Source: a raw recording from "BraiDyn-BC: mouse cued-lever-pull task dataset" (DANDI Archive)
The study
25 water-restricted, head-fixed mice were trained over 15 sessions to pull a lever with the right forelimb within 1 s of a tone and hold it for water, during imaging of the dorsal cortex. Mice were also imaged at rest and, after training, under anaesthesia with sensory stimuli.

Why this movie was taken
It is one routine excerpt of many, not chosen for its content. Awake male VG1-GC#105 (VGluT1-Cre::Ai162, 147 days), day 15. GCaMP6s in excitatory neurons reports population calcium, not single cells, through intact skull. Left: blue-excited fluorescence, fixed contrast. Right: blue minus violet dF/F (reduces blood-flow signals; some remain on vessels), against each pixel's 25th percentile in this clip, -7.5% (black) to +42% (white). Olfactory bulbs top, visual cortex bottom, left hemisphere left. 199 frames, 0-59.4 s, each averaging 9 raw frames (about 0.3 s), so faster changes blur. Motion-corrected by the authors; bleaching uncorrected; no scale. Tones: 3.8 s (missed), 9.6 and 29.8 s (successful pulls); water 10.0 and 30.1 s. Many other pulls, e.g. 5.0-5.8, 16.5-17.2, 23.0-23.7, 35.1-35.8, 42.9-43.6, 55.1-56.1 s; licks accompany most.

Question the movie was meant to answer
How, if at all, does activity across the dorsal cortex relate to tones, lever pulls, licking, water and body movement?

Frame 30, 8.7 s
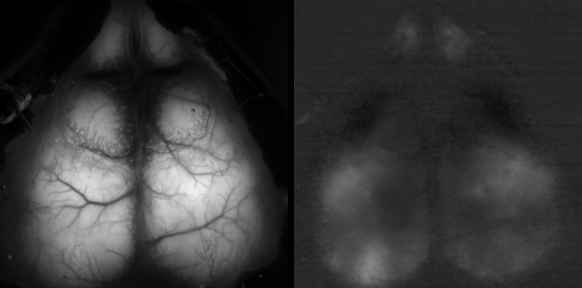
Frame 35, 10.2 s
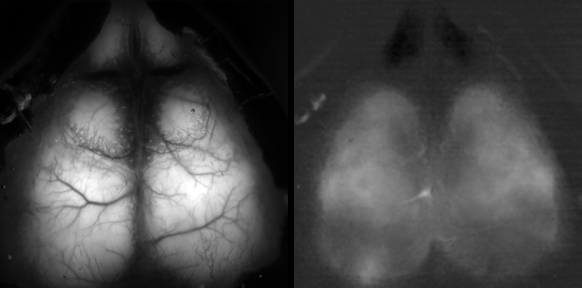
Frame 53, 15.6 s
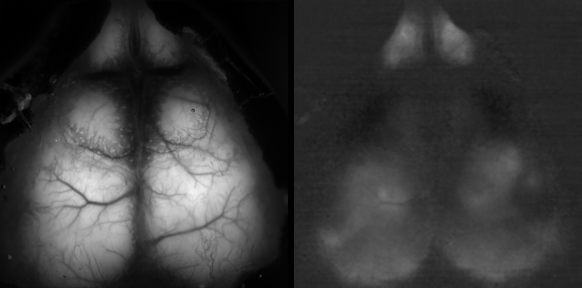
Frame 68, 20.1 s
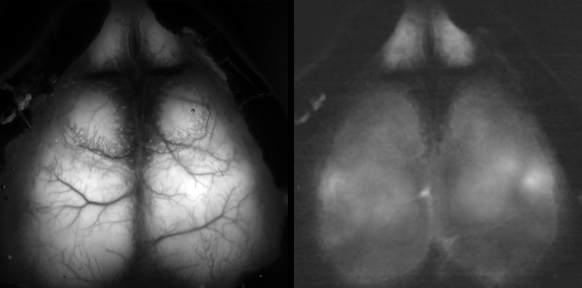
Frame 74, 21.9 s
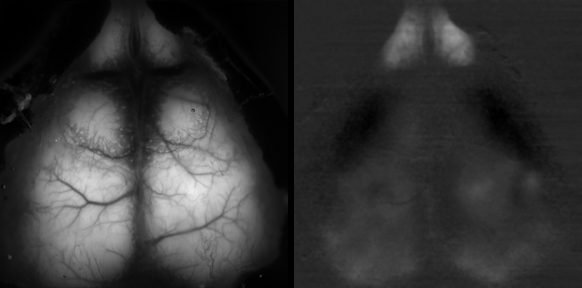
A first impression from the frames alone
The bulbs run behind the cortex, dark as bouts start and bright as they end. Seen: the bulbs are clearly below reference while cortex is rising at 10.2, 35.4 and 46.2 s, and bright over a nearly silent cortex at 18.6 and 21.9 s. The notes put the lag near 0.6 s and report it in another session and another mouse. Established: mitral and tufted cells are driven by breathing, and licking or pulling can alter breathing. Inference: each bout may include a brief breath-hold or slowed breathing, then a burst of sniffing. Alternatives are delayed blood overcorrection or brain motion in these dim, anterior structures.

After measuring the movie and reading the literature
Smell centres rise later than cortex during movement
In four awake mice pulling a lever and licking, the olfactory bulbs brightened about half a second later than the rest of the visible brain surface in 48 of 53 pulls; faster sniffing is a likely but untested cause, and nothing shows a breath-hold.

What decides the cause was not recorded: there is no breathing trace, no GFP control and no separate violet channel. The timing, however, can be measured.

The olfactory bulbs rise after the cortex. Around pulls preceded by at least 2 s without one, the bulb reached half its rise later than sensorimotor cortex in 48 of 53 events from five awake clips of four mice, by a median 0.55 s, after blood correction (50 of 53 in blue alone). In the main movie the whole-clip lag is 0.6 s (r = 0.70, against 0.48 at zero lag), and no cortical block of 3031 lags that much. Under anaesthesia, in one clip, the coupling is much weaker but not zero, and the two bulbs drift independently.

Several results limit this. The order of peaks is less secure than the order of rises: after blood correction the main-movie bulb peaks later in only 6 of 12 pulls (39 of 53 overall), so blood absorption probably exaggerates the late peak in the blue channel. Motion explains 5% of bulb variance in the main movie but up to 27% elsewhere, and weakens the lag in rec_16130820. Averaging nine frames blurs timing to about 0.3 s, but equally for all regions.

The darkness at bout onset is real here, 9 of 12 pulls against 3.2 expected, but 8 of 12 were already dark beforehand. It exceeds chance in only 2 of 5 awake clips. An additional dip at onset is significant in none, and in bouts lasting several seconds the bulb is bright during the bout. The darkness is therefore mainly a trough between bouts that lifts late. A breath-hold is not supported.

My inference, about 65% likely, is that sniffing quickens with each bout and bulb calcium sums over successive breaths. Smoothing the cortical trace predicts the bulb better than a delay in four of five awake clips, though not in this movie. The nearest paper I opened, PMC3610170, shows sniff bursts in clean air raising whole-bulb fluorescence in awake mice. Another reports sniffing facilitated before locomotion peaks, though after brain stimulation in rats. Arousal is the main rival: the source paper says its pull-aligned bulb trace matches pupil dilation, which starts after the pull, in one session.

The source thus partly contains the result. What is left as new is the measured lag across 53 pulls in four mice, made of known ingredients. The dataset's face video tracks the nose and nostril wall; extracting breathing from it, with pupil size as competitor, would decide between sniffing and arousal.

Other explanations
1. Arousal, centrifugal or reward-related drive without a breathing change (about 20%). For: the source paper says the bulb trace closely matches pupil dilation, which begins after the pull in its example session. Against: nothing here separates the two.
2. Brief breath-hold at onset (about 7% as a contributor). For: small drops in 7 of 12 main-movie pulls. Against: mean -1.0%, p = 0.24; other movies +0.3 to +4.5%; already dark before 8 of 12 pulls.
3. Blood-related artefact (about 8% as the main cause; likely a contributor to peak timing). For: the late peak is clearer in blue (49 of 53) than after correction (39 of 53), and in the corrected main movie is only 6 of 12. Against: later half-rise survives correction in 48 of 53. In cortex the inferred violet signal falls 0.9-1.2 s after blue rises in awake movies, the wrong sign for a late brightening. The bulb's own violet signal could not be recovered because of the damping of dim pixels.
4. Brain motion (below 5% in the main movie). Bulb-region shift SD 0.05 px or less; it explains 5% of main-movie bulb variance, up to 27% elsewhere. After removal the blue lagged peak is 0.65-0.74 in four awake movies but falls to 0.33 in rec_16130820, where motion may contribute.
5. Scatter from cortex. Against: no cortical block has a lag of 0.6 s or more in any movie. Limit: the dim gap tissue correlates with bulb and cortex, so some mixing exists.

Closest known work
Nearest: PMC3610170 (opened). Wide-field GCaMP2 in mitral/tufted cells of head-restrained awake mice; sniff bursts raise whole-bulb fluorescence even in clean air, by summation. Same: whole-bulb calcium signal without odour, awake. Differs: respiration measured; no movement task; no neocortex.
PMC12307678 (source, opened): bulb trace aligned to pulls, matching pupil dilation in one session; no bulb-cortex lag in the passages read.
PMC6893036 (opened): locomotion raises breathing rate, and oxygen rises in bulb arteries; no bulb calcium.
PMC9298976 (opened): rat bulb and M1 potentials after medial forebrain bundle stimulation; sniffing is facilitated before locomotion peaks. This goes against a generally late sniff, though it is stimulation-evoked.
PMC7378796 (opened): sniff-locking of bulb neurons, awake and anaesthetised; cellular, no task.
Left as new: the measured bulb-after-cortex lag around pull/lick bouts, 48 of 53 pulls, 4 mice. I found no paper reporting it (searches).

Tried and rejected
Active dip at bout onset: 0 of 5 awake movies. Burst specific to bout end: inconsistent, 6 of 13 long bouts up, 4 down. 'Dark as bouts start' as a general rule: 2 of 5 movies. 'Absent under anaesthesia': narrowed to 'much weaker' after a shift test. 'Later peak' as the main statistic: replaced by half-rise because peak order weakens after blood correction. Motion and scatter: insufficient for the main movie. The dim gap between bulb and cortex is not a clean control. The first motion script failed on a library argument; the gradient method that replaced it recovered an imposed 0.3 px shift.
Processing: each frame averages 9 raw frames, so 0.6 s is two frames and finer timing is unknown; averaging the same frames for all regions cannot delay the bulb alone. Averaging can alias single breaths into noise, but not lock them to pulls. The 25th-percentile reference makes 'dark' relative, not suppression below rest. The violet subtraction affects peak order. The clips are 60 s excerpts, one or two per mouse.

